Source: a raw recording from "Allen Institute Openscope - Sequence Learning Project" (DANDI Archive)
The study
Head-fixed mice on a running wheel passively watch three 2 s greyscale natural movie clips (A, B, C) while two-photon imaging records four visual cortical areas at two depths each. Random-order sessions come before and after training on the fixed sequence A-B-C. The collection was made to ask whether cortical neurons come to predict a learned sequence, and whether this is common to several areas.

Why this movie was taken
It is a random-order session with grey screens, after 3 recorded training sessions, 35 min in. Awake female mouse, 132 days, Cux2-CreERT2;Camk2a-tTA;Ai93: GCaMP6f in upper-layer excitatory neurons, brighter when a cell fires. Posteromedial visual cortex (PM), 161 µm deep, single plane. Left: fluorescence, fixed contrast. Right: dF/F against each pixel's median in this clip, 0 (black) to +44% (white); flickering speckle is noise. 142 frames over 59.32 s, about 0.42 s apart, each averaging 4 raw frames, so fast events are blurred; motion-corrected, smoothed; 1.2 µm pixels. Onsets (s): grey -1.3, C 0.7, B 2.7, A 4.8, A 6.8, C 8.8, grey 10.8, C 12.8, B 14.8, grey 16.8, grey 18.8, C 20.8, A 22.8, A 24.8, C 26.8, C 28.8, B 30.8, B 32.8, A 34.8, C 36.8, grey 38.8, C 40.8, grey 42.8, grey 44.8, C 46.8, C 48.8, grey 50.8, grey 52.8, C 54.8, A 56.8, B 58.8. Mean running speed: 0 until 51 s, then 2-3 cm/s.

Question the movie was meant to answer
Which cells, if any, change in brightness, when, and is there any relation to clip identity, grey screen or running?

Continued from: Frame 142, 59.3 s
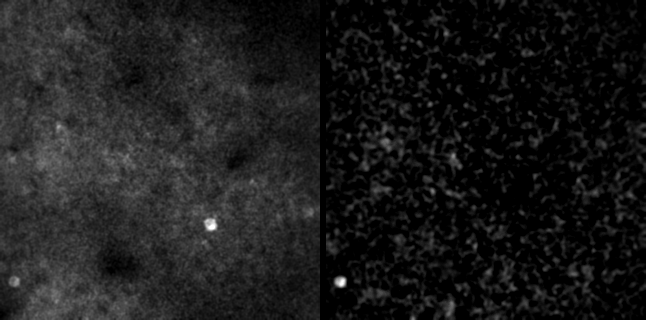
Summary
PM layer 2/3 behaves as a sparse network: against a diffuse glow of neuropil, a few excitatory neurons at a time spike, fill with calcium for about 0.4-2 s, then clear it. Several return at matching moments of a clip. In A, a neuron in the upper field fires 0.1-0.4 s in (5.0, 25.2, 34.9, 57.2 s), a soma with branched processes lights up at 1.0-1.4 s (8.0, 24.0, 26.1, 35.8 s), and a vessel neuron fires near the end (6.7, 26.5, 36.6, 58.9 s). In B, a mid-field neuron fires at 1.2-1.6 s (16.0, 32.0, 34.1 s) and a small group follows as the clip ends. A corner neuron favours C. Proximal dendrites light up in the stronger bursts and dim before the soma. PM is quieter in grey but not silent: the brightest soma bursts at 39.5 s, several cells and the neuropil brighten at 45.4 s, and a patch near the vessel stays active for about 7 s. The focal plane appears steady throughout.

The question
Partly answered. B: the mid-field neuron fired in three of four complete Bs, staying near baseline in the first. Cells in the late-B group fired around the end of three or four of four Bs, mostly weakly after 32.4 s, and the two tested showed no such late firing in other clips. A: the early cell answered four of six As, and once the start of a C (29.0 s); the vessel neuron fired late in four of six As, but also late in some Cs. C: one corner soma was active in seven of eleven Cs at varying times, silent in four, and outside C apart from carry-over only at 58.9-59.3 s. Neuropil was on average about 1.4% lower in grey than in clips, though single rises (45.4 s) ignored the screen. No cell reliably marked grey. Slow running brought no sustained rise, but lasted only about 8 s. The cells were picked after seeing the movie and trials are few. Learned prediction cannot be judged from it.

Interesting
1. Different neurons take fixed places within A and within B, even when a clip follows itself. Each may detect one feature passing its receptive field. Fairly sure for B, moderately for A. In the same field one day later, the mid-field neuron again fired 1.3-1.5 s into three of eight Bs and the vessel neuron again at the end of several As. Test with all trials, receptive-field mapping, and clips reversed or cut into segments.

2. Proximal dendrites brighten with strong bursts and fade before somata (5.0-5.5, 32.0-32.4, 36.6-37.0 s). Back-propagating spikes and faster clearance from thin processes could explain this. Fairly sure of the order, less of the cause, because thin processes fall below the noise sooner. Test with faster imaging of single cells in several planes.

3. In grey, several cells and the neuropil brighten together at 45.4 s, then activity narrows to one site. This could be spontaneous recurrent activity or a brief arousal. Moderate confidence that it is neural, since the field's fine structure does not change; low confidence in the cause. Test with pupil and face video, a calcium-insensitive reference label, and many grey periods.

